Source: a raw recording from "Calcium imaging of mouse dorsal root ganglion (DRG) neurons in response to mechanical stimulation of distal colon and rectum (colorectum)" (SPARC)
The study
The authors image mouse dorsal root ganglia (DRG, T12 to S1) ex vivo, still connected to the colorectum, to characterise how colorectal sensory neurons respond to mechanical and chemical stimuli and where they lie.

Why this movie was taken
It is one of many recordings made to survey responses ganglion by ganglion; it was not chosen for what it shows and may be uneventful. It films the S1 DRG of mouse 20200924 (saline group; sex and age not given) in widefield. VGLUT2 sensory neurons express GCaMP6f, brighter when calcium rises. The stimulus, read from the file name, is graded colorectal distension (steps from 15 to 60 mmHg); onset times are not recorded. Only a small share of the neurons serve the colon. Left: fluorescence, reduced in size. Right: the same field, aligned, showing local rise over baseline relative to surroundings (black none, white 7%), lightly smoothed in space and time. The right panel hides field-wide changes; focus shifts, movement or debris can light it up, and rings or crescents are probably dust. One frame in 7 of 1225 was kept (175), so brief events can be missed. No time stamps or reliable scale; complete recordings in this series last about 30 to 35 s.

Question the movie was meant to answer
Do any neurons in this ganglion change calcium during colorectal distension, and if so which ones, when and for how long?

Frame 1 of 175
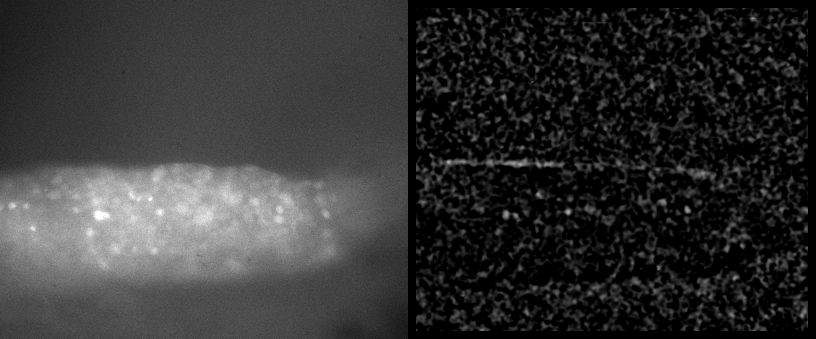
The S1 dorsal root ganglion houses the cell bodies of sensory neurons whose axons run out to pelvic targets, including the distal colon and rectum, and centrally to the sacral cord. When the colorectal wall stretches, mechanosensitive endings depolarise, and spikes travelling toward the cord can also invade the soma. There they open voltage-gated calcium channels, and GCaMP6f brightens as it binds the incoming calcium. In other preparations this rise takes a fraction of a second and clears more slowly through pumps and buffering, so firing can outlast or blur into single events. Graded distension asks which VGLUT2 neurons are recruited; low- and high-threshold afferents should differ in when they join.

At the start the ganglion appears to be at rest. Many round somata glow dimly through the tissue, and a few, including a cluster toward one end, are much brighter. Steady brightness alone cannot separate high resting calcium from heavy reporter expression or unhealthy, calcium-loaded cells. The change map shows no strong rise: a few faint soma-sized spots could be slight spontaneous activity or baseline drift, while the line tracing the ganglion's margin is probably a small tissue shift. No colonic afferent can be identified yet.

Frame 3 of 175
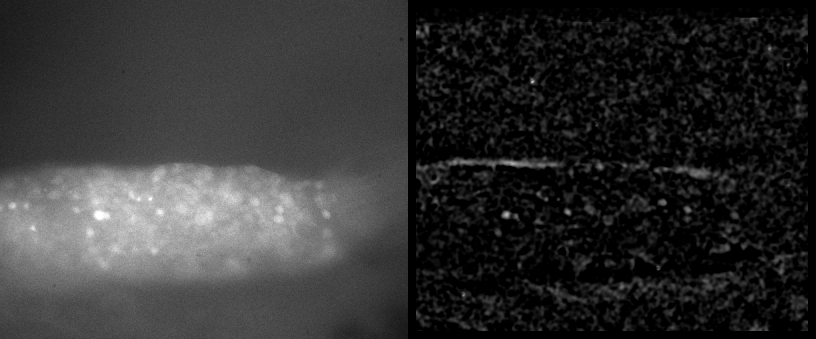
The ganglion still looks essentially at rest, with no convincing recruitment of neurons over what is probably less than half a second. A handful of somata sit slightly above baseline, including one in the bright cluster, the bright cell next to it, and two neighbours toward the opposite end. They were already raised at the start and hold nearly steady. A firing neuron would be expected to show a rapid climb and slower decay as calcium enters and is cleared, and none of these cells shows that. One further soma near that far end becomes faintly visible, but barely above the flicker.

Because most of the raised cells are also among the brightest, early bleaching or slight movement could explain the offset as well as low ongoing activity could. The line along the ganglion's margin strengthens a little, consistent with the tissue shifting, not with neurons firing. Whether distension has begun cannot be told.

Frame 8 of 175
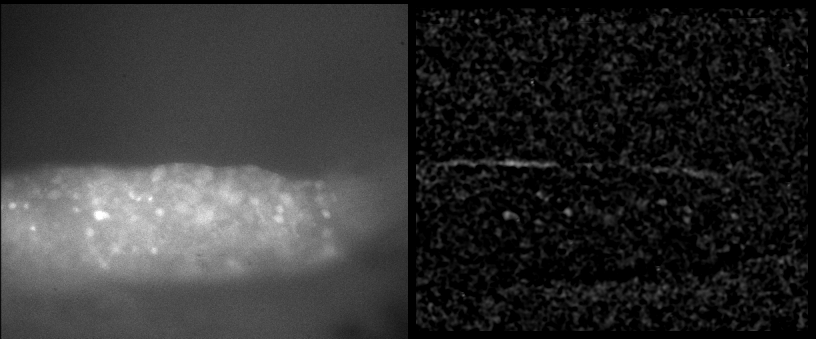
No neuron is recruited over this interval, probably about a second: no soma shows the quick rise in GCaMP6f expected when a spike train opens its calcium channels. The few slightly raised somata drift down or hold. The brightest one, in the cluster, loses part of its small excess, while its nearby bright neighbour and the cells toward the opposite end change little.

A slow decline could be calcium being pumped out after firing that preceded the recording. However, the whole field, including tissue-free background, dims by about 1% over the same time, so bleaching or settling is the simpler explanation. This weakens the case for ongoing activity in those cells.

At the end of the interval the ganglion starts to be displaced. The same movement begins at the same point in two other distension recordings of this ganglion, so it is probably the programmed stimulus pulling through the attached colorectum and nerve. That makes this the likely onset of the first, lowest pressure step, although pressure itself is not recorded and gut stretch need not reach the endings at the same instant.

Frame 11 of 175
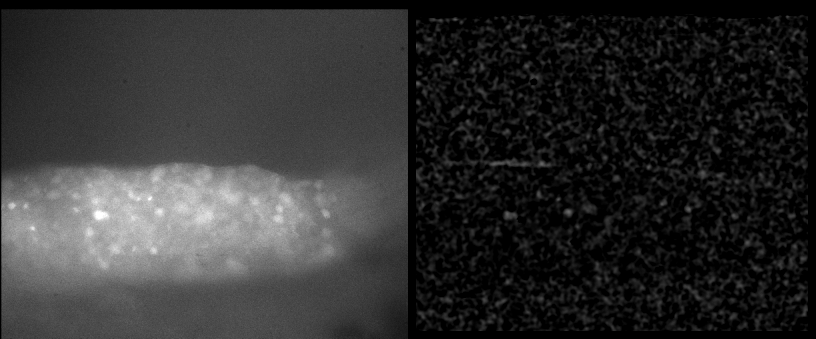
The first pull on the ganglion continues and then levels off, and no soma yet shows a clear GCaMP6f rise. The displacement about doubles within a few tenths of a second and then nearly holds, as expected if the colorectum has filled to a low pressure and the nerve now carries a steady load.

The small excesses seen since the start mostly shrink: the two neighbours toward the far end sink almost into the flicker, while the cluster soma and its bright neighbour keep only a weak remnant. The cell-free margin drops as the tissue moves, so these falls need not be calcium being cleared.

A soma-sized patch on the ganglion's lower edge starts to rise as the load comes on, but it stays close to the flicker and the edge is also where displacement shows most. It cannot yet be counted as recruitment.

If this is the first distension step, its rising phase passes without strong firing in the somata in focus. An afferent that responds to the held stretch, or to a later contraction, would appear only after a delay.

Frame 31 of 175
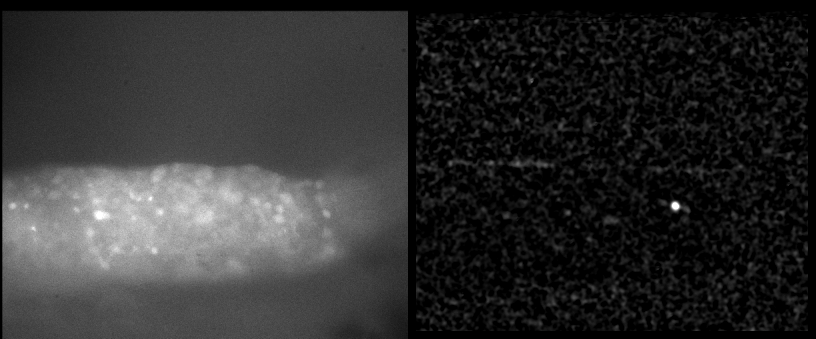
One neuron toward the far end of the ganglion becomes active, the first convincing recruitment in this movie. It begins roughly 1.8 s after the ganglion was first displaced and while that displacement is held steady. Its GCaMP6f signal climbs about 16% above baseline in roughly 0.6 s, halves in about half a second, and loses most of the rise by about 1.3 s. It then climbs to the same height again and is still high. That sequence suggests two bursts of spikes, each opening soma calcium channels, with buffering and pumps clearing much of the calcium between them. In these somata GCaMP6f usually needs 1 to 2 s to return to baseline (PMC6513768), so the decay reflects clearance and reporter as well as the end of firing.

The cell was inconspicuous beside its brighter neighbours at rest. Tissue movement is an unlikely cause: adjacent somata stay nearly unchanged and the position does not shift during either burst.

A colonic afferent excited by the held low distension, or by a gut contraction it provokes, could fire this way. The same neuron fires a similar pair of bursts during the first load in another recording of this ganglion, which favours an evoked response over chance firing.

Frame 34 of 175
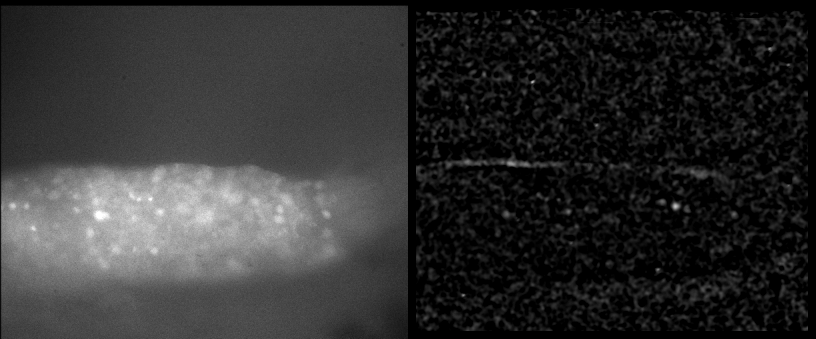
The active neuron starts clearing calcium as the first load on the ganglion is released. Its GCaMP6f signal falls from about 14% above baseline to about 6% in roughly 0.6 s and is still distinct at the end. This is what buffering and extrusion would produce once a burst has ended or slowed, with the reporter's own unbinding setting part of the pace. The decline resembles the one after the first burst, so this cell fires in bouts and not in a sustained train.

The ganglion springs about halfway back during the fall, as expected if the gut was emptied at the end of a pressure step. The calcium signal had already passed its peak just before that, so the release need not be what stopped the firing.

Somata on either side of it and one nearer the far end become slightly clearer. They do so as the cell-free margin and specks outside the ganglion brighten with the springing tissue, so movement or focus explains them better than recruitment. The active neuron fades against that trend, so its fall is a real calcium decline.

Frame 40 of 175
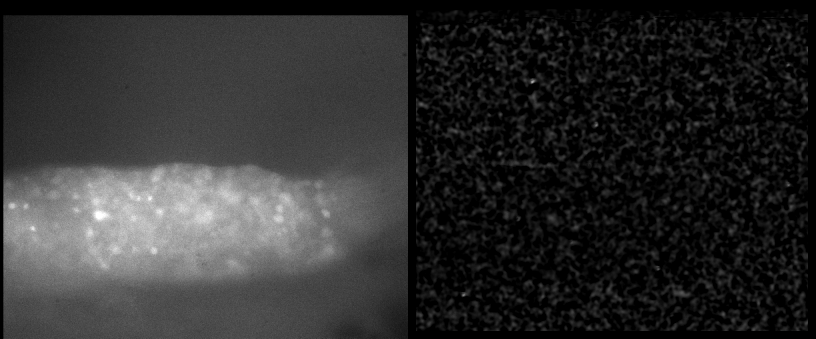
The active neuron keeps clearing its calcium and comes close to rest. Its GCaMP6f signal falls steadily from about 6% above baseline to about 2% over roughly a second, with no new rise, so firing has probably stopped or become too sparse to hold somatic calcium up. The whole return since the second burst takes about 2 s, in line with the 1 to 2 s reported for GCaMP6f in these somata (PMC6513768).

This happens while the ganglion rests near its unloaded position, between one pull and the next. The somata beside it, and the faint ones elsewhere, persist through that period with the cell-free margin and fade with it, which strengthens the view that they follow tissue position and are not recruited.

At the end the ganglion is pulled again, further than before. That jump comes only after the neuron's signal has nearly gone, so it did not cause the decline. It recurs at the same moment in other distension recordings of this ganglion, so it probably marks the second pressure step. No soma brightens within this first moment of it.

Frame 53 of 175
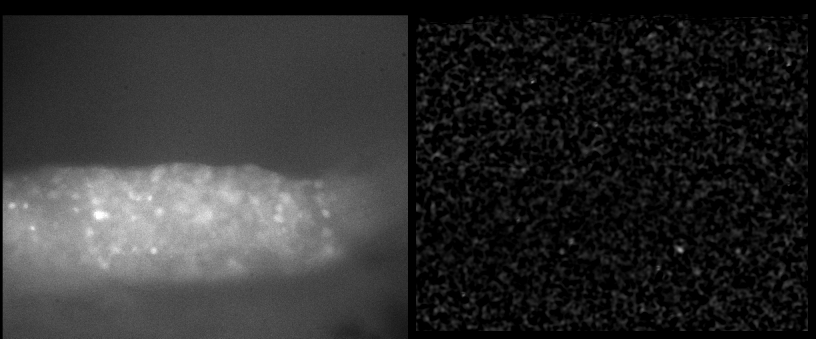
The same far-end neuron fires again about a second after the second pull on the ganglion. Its GCaMP6f signal climbs from the flicker to about 10% above baseline within about 0.4 s, halves within the next 0.4 s and is nearly gone by about a second. One short burst, smaller and briefer than the two before, would produce this. Neighbouring somata do not brighten and the ganglion's position is steady, which argues against movement. Bursts under both loads so far fit an afferent sensitive to distension that adapts quickly. In a second recording of this ganglion the same cell likewise gives one weaker burst in the second load.

As that cell quietens, a different soma nearer the ganglion's lower margin brightens, clearly only now, about 2 s into the held load. It may be a second responder, but its decay has yet to be seen.

A soma-sized patch on the lower edge also rises as the load comes on and fades after about 1.5 s while the tissue stays put. That could be a phasic response in a deep, blurred neuron, but it is weak and edges respond to displacement. Another faint mid-ganglion spot comes and goes too weakly to count.

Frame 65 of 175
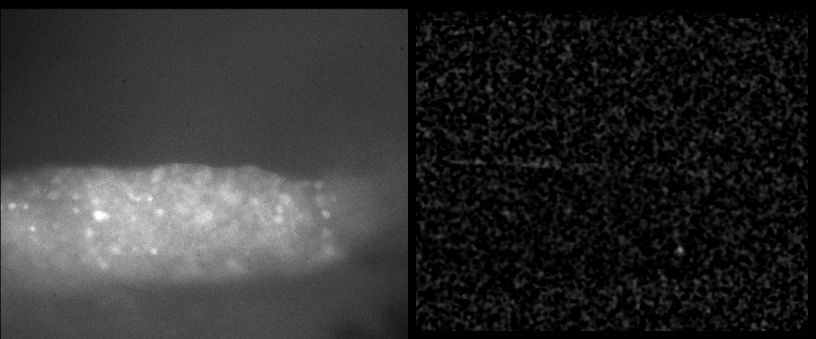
The soma near the ganglion's lower margin fires again after a short pause, which strengthens the case that it is a second active neuron. Its GCaMP6f signal stays up for a few tenths of a second, falls close to the flicker within about another half second, then returns and grows over roughly a second and a half. It is still present now, weaker than the first neuron's bursts. Brief calcium entry, clearance and renewed entry from a few spikes would produce this. In these somata a single spike can already give a change above 3% (PMC6513768), so very little firing is needed.

Both bouts fall inside the second, held displacement of the ganglion, while its position is steady, so movement is not the cause. At the very end the tissue springs back and the upper margin lights up, as expected when a pressure step is released; the soma had brightened before that.

The earlier bursting neuron stays quiet for the rest of this load. The two cells therefore respond at different times within what is probably the same distension step, one early and brief, the other late. Different adaptation or ending location could explain that, and so could spontaneous firing in the second cell.

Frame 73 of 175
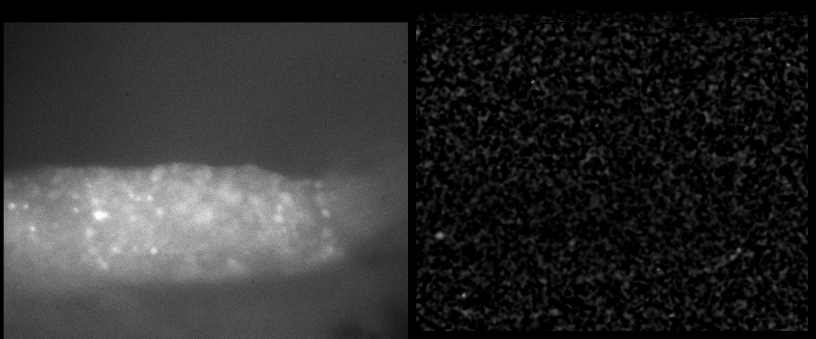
The neuron near the lower margin ends its second bout as the ganglion springs back: its GCaMP6f signal weakens at once and is in the flicker within roughly half a second, as expected if firing stops when the load is released and the soma clears its calcium. A focus change with the release could exaggerate the fall. It shows only a slight new rise at the end.

A different soma joins at the opposite end of the ganglion, beyond the bright cluster. A faint trace there grows over about a second into a compact spot, beside a small bright cell, and it is still up. It rises while the ganglion lies slack between loads and strengthens as the upper margin fades, which favours calcium entry over movement, but its decay has yet to be seen. Firing that starts between loads does not look like a direct response to distension.

Several mid-ganglion somata brighten and fade with the margin, so they are probably moving, not firing.

At the end the ganglion is pulled again, further than in either earlier load. This is probably the third pressure step; its effect on firing cannot be judged within this first moment.

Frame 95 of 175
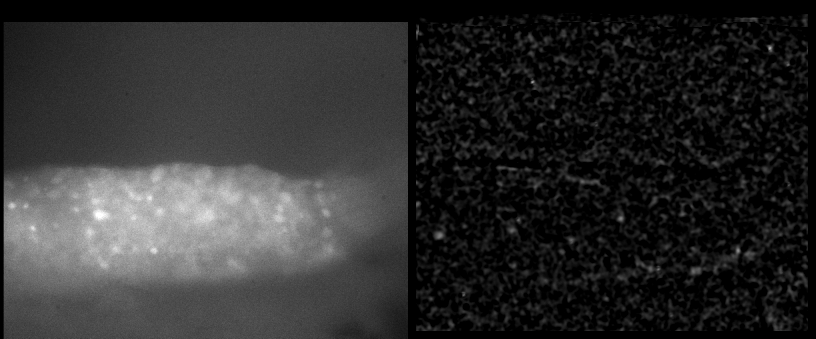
Several somata rise and fall while the ganglion is held at its third, larger displacement. The soma beyond the bright cluster fires in repeated bouts: its GCaMP6f signal peaks at about 5%, sinks nearly to baseline over a bit more than a second, then returns within about a second and stays up, fluctuating. Bright cells around it do not change with it and the tissue is still, so these are calcium rises and not movement. Because it was already rising before this load, the load need not be the cause.

The earlier responder near the lower margin gives another short bout just after the load begins and is silent within half a second.

A separate, broader soma on the lower edge climbs over about 2 s and fades over the next 2 to 3 s, all under constant displacement. A deep neuron driven by the held distension, then adapting, would do this; cells in other recordings of this ganglion at the matching place also rise under load. The paired somata toward the far end simply stay up with the margin and are better explained by tissue shift.

A mid-ganglion soma flickers on once, then returns and is clear now, with its decay unseen. The first bursting neuron stays silent.

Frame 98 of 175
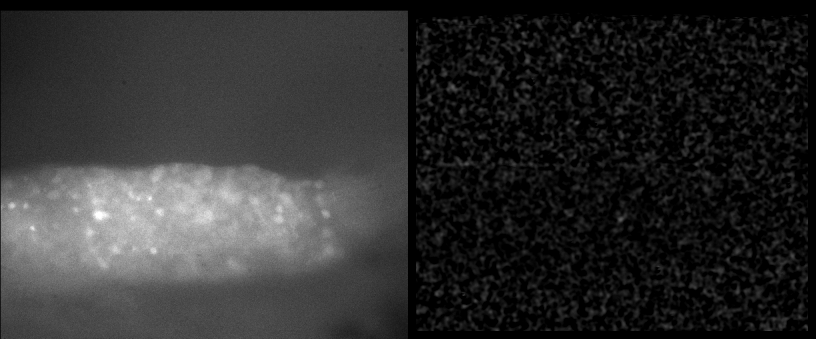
The ganglion springs back from its third displacement, and most of the activity and apparent activity subsides within roughly half a second. The soma beyond the bright cluster loses its second GCaMP6f rise progressively, to a trace. Calcium clearance after a burst could produce that decline, and if the spring-back marks the release of a pressure step, loss of drive could have ended the firing. The margins, the soma-sized spots along the lower edge and specks outside the ganglion fade over the same interval, so refocusing as the tissue moves adds to the effect.

The mid-ganglion soma behaves differently: it dips only slightly and keeps a small excess, about 3% above its baseline, through the release. Calcium that is renewed by occasional spikes, or cleared slowly, would outlast the load in this way. Its persistence through a large change of position argues against movement.

No new neuron is recruited by the release itself, so unloading the gut produces no visible off-response here.

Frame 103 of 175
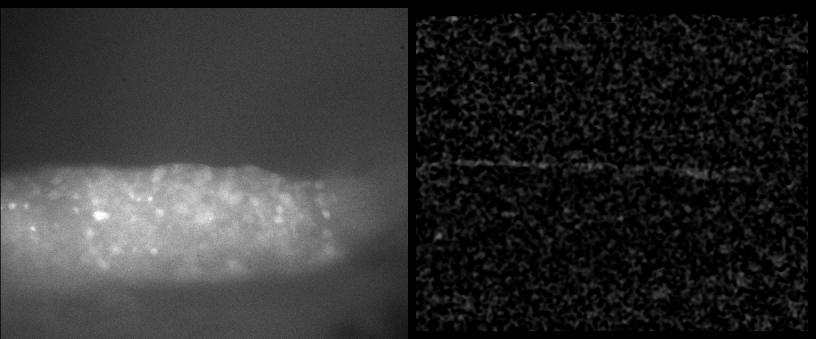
The ganglion lies slack between loads for roughly a second, and a few somata stay or become weakly active without any pull on the tissue. The mid-ganglion soma holds a small GCaMP6f excess of 3 to 4% throughout, so sparse spikes probably keep renewing its calcium; its excess is weak, but it does not follow the upper margin, which strengthens meanwhile.

The soma near the lower margin brightens briefly, for about half a second, then returns to the flicker. A spike or two would be enough, and because the ganglion is unloaded this looks like spontaneous firing.

The soma beyond the bright cluster returns as a small spot near the end. Another short burst is possible, but the cell-free margin has been strengthening and the brightest cluster soma gains a faint streak, so tissue displacement could contribute. Its decay would help decide.

The first bursting neuron stays silent. Activity between loads shows that not every transient in this ganglion needs distension.

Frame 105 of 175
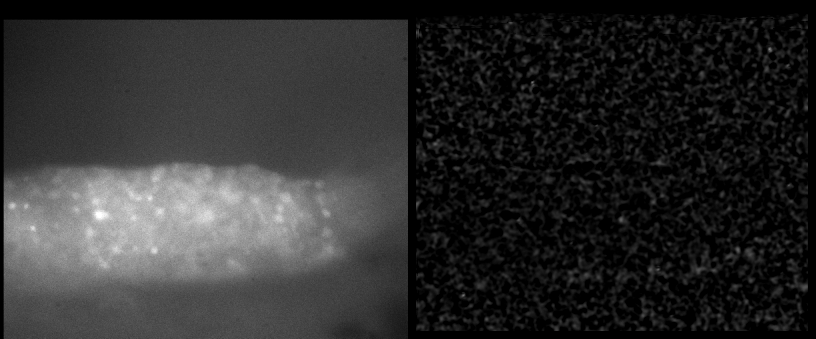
The ganglion starts to be pulled again, and over what is probably less than half a second no neuron is clearly recruited. The pull comes after the same short slack period as the two before it, which fits the next step of a timed series of distensions.

The small spot beyond the bright cluster weakens at once, and the upper margin fades in the same order. It does not outlast the margin, so this latest rise may owe something to tissue displacement, although calcium clearance after a few spikes could look similar.

The faint mid-ganglion soma behaves differently. Its small GCaMP6f excess persists while the margin disappears and the tissue jumps. That independence makes simple movement less likely and favours sparse firing or slow calcium removal, but the signal barely clears the flicker.

With the jump, a diffuse band lights up along the lower margin without resolving into individual somata. Displacement or a focus change explains it better than neurons firing together.

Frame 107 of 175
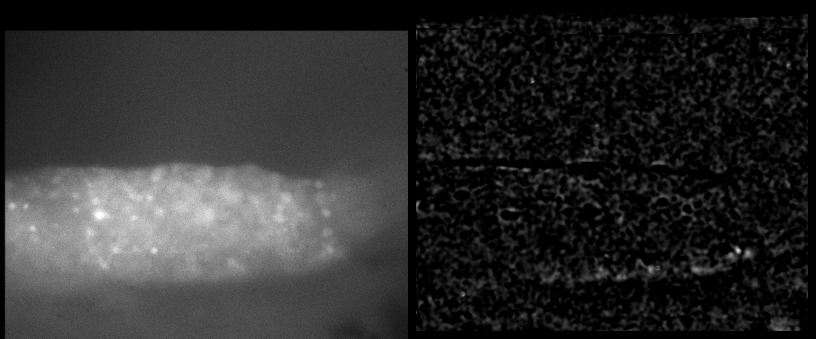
The ganglion is pulled to its largest displacement so far, and probably tilted or pushed slightly out of focus, with no clear sign of neurons being recruited together. It completes the jump within a few tenths of a second. Each pull has been larger than the one before, as expected if rising pressure steps stretch the colorectum and draw on the nerve, so this is probably the highest of the graded distensions.

Many somata, including the brightest in the cluster, turn dark at their centres with faint rims. Blurring spreads a cell's light in this way, whereas calcium entry should brighten the whole soma. The upper margin splits into bright and dark edges at the same moment, and the lower-margin band strengthens, so they share a mechanical cause.

Two compact spots at the band's far end, near small bright somata, stand out most. They could be afferents firing as the gut is stretched, but they appear with the shift, as they did more weakly in the earlier loads, so a calcium response is unproven; decay while the tissue stays displaced would support one. The faint mid-ganglion soma persists, then becomes less distinct.

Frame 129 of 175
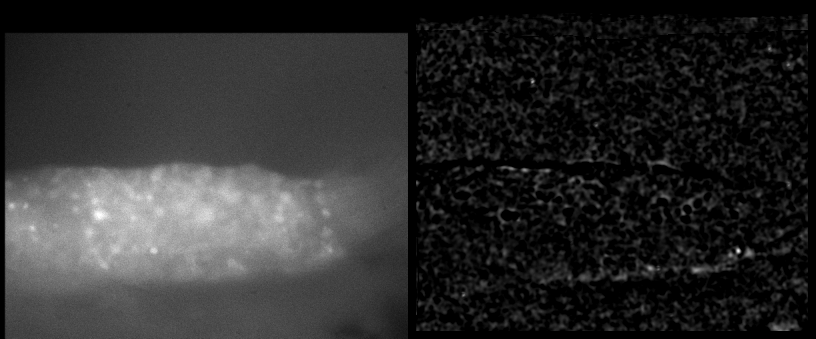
The ganglion stays displaced for roughly four seconds, and under this held load the soma near the lower margin fires in two short bouts. Its GCaMP6f signal rises and falls once midway, then more strongly in the last second, appearing blurred because the tissue is slightly out of focus. The displacement is steady through both bouts, so calcium entry explains them better than movement. This is the same cell that fired in the second load, and in another recording of this ganglion it is active for much of the strongest load. It may be a distension afferent, although it also fires weakly when the gut is slack.

The broader soma on the lower edge peaks as the load comes on, drops by about half within less than a second and then holds. Adaptation would do this, but part of its signal is probably displacement.

The compact spots near the far end of the lower margin strengthen slightly and then hold with the tissue position, so displacement of small bright cells remains the simpler reading. Dark-centred somata across the ganglion likewise show that it has not sprung back.

The first bursting neuron stays silent. Blur lowers contrast by only several percent, too little to hide bursts of its earlier size.

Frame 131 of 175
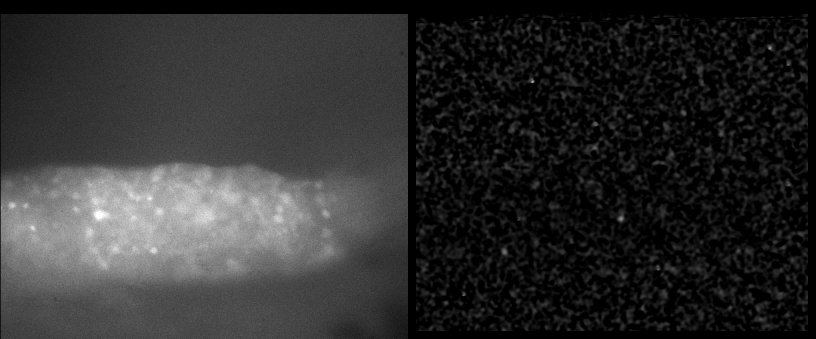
The ganglion springs back most of the way toward its earlier position and focus within probably about 0.4 s, releasing the largest load. The hold lasted about as long as the earlier ones, so this is probably the end of the last pressure step, with the gut emptying and the nerve slackening. Somata near the bright cluster regain sharper outlines, while the dark centres, rims and split upper margin mostly disappear.

The two compact spots at the far end of the lower margin fade with the lower-margin band and are gone now. That coupling makes displacement much more likely than tonic firing, although neurons that fired only while being pulled cannot be excluded.

As the artefact clears, the mid-ganglion soma that was faintly active before the load becomes a small distinct spot, with a weaker one below the bright cluster. Its calcium may have stayed slightly raised under the blur, or it may have fired a few spikes on release; refocusing alone could also make it reappear. No neuron shows a clear burst at release.

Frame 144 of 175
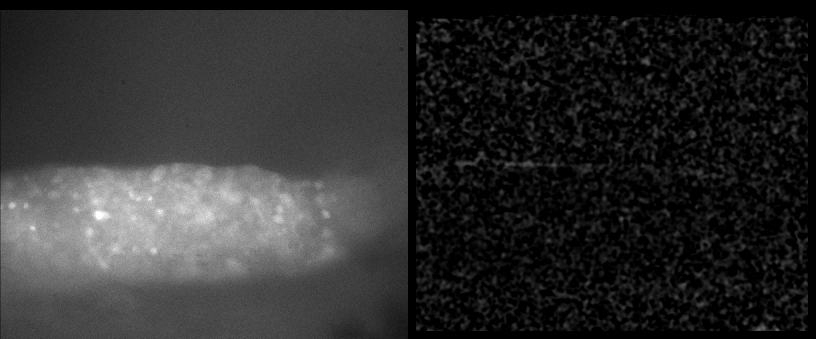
A mid-ganglion soma probably fires in two short bouts as the ganglion lies near its recovered position, with the gut presumably slack. Its GCaMP6f signal fades by about half over roughly a second. It then returns within about half a second to a compact spot brighter than before, about 7% above baseline, and sinks to about half again over probably less than a second. Calcium entry during a few spikes, followed by buffering and extrusion, would produce this cycle. The second rise, with the tissue nearly still, means refocusing after release cannot be the whole explanation.

A second, weaker soma toward the far end brightens with that return and outlasts its peak slightly before fading, and the responder near the lower margin flickers weakly. They could share an input, but a small focus change could also link them. The upper margin strengthens mainly after their signals have faded, which argues against simple displacement.

The brightest cluster somata show no burst. Because these small rises come after the load has been released, they are not a response to stretch being applied; an after-effect, a gut contraction or spontaneous firing are all possible.

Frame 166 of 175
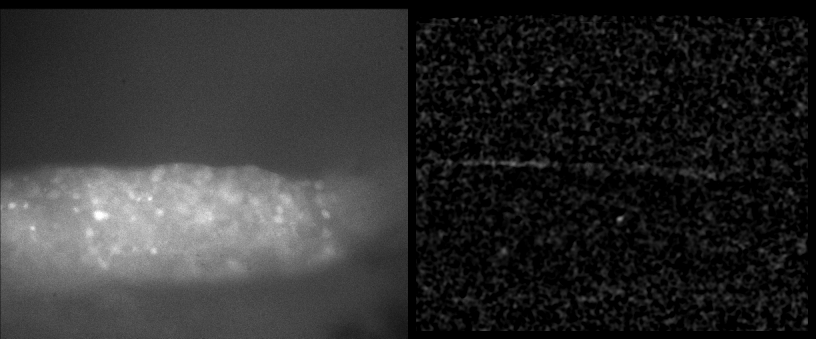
A mid-ganglion soma, probably the one that fired in short bouts in the last note, now takes up calcium and holds it. Its GCaMP6f signal climbs from near the flicker to a compact spot within probably about a second. It stays up for roughly another three seconds, about 5% above baseline, fluctuating and strongest late in that period. The first bursting neuron lost most of its calcium in about a second, so a rise this long suggests continued or repeated spiking that keeps renewing calcium entry, though slower extrusion in this cell could also stretch it.

The brightest cluster somata show no matching rise and nearby tissue is unchanged, which argues against movement. The upper margin does strengthen gradually, so slow drift could add a little. The responder near the lower margin flickers on twice early and then falls silent; a weak spot below the bright cluster is not convincing.

The ganglion lies close to its unloaded position throughout, so a slowly adapting afferent held under stretch is an unlikely reading. Spontaneous firing, or activity left over after the distensions, fits better.

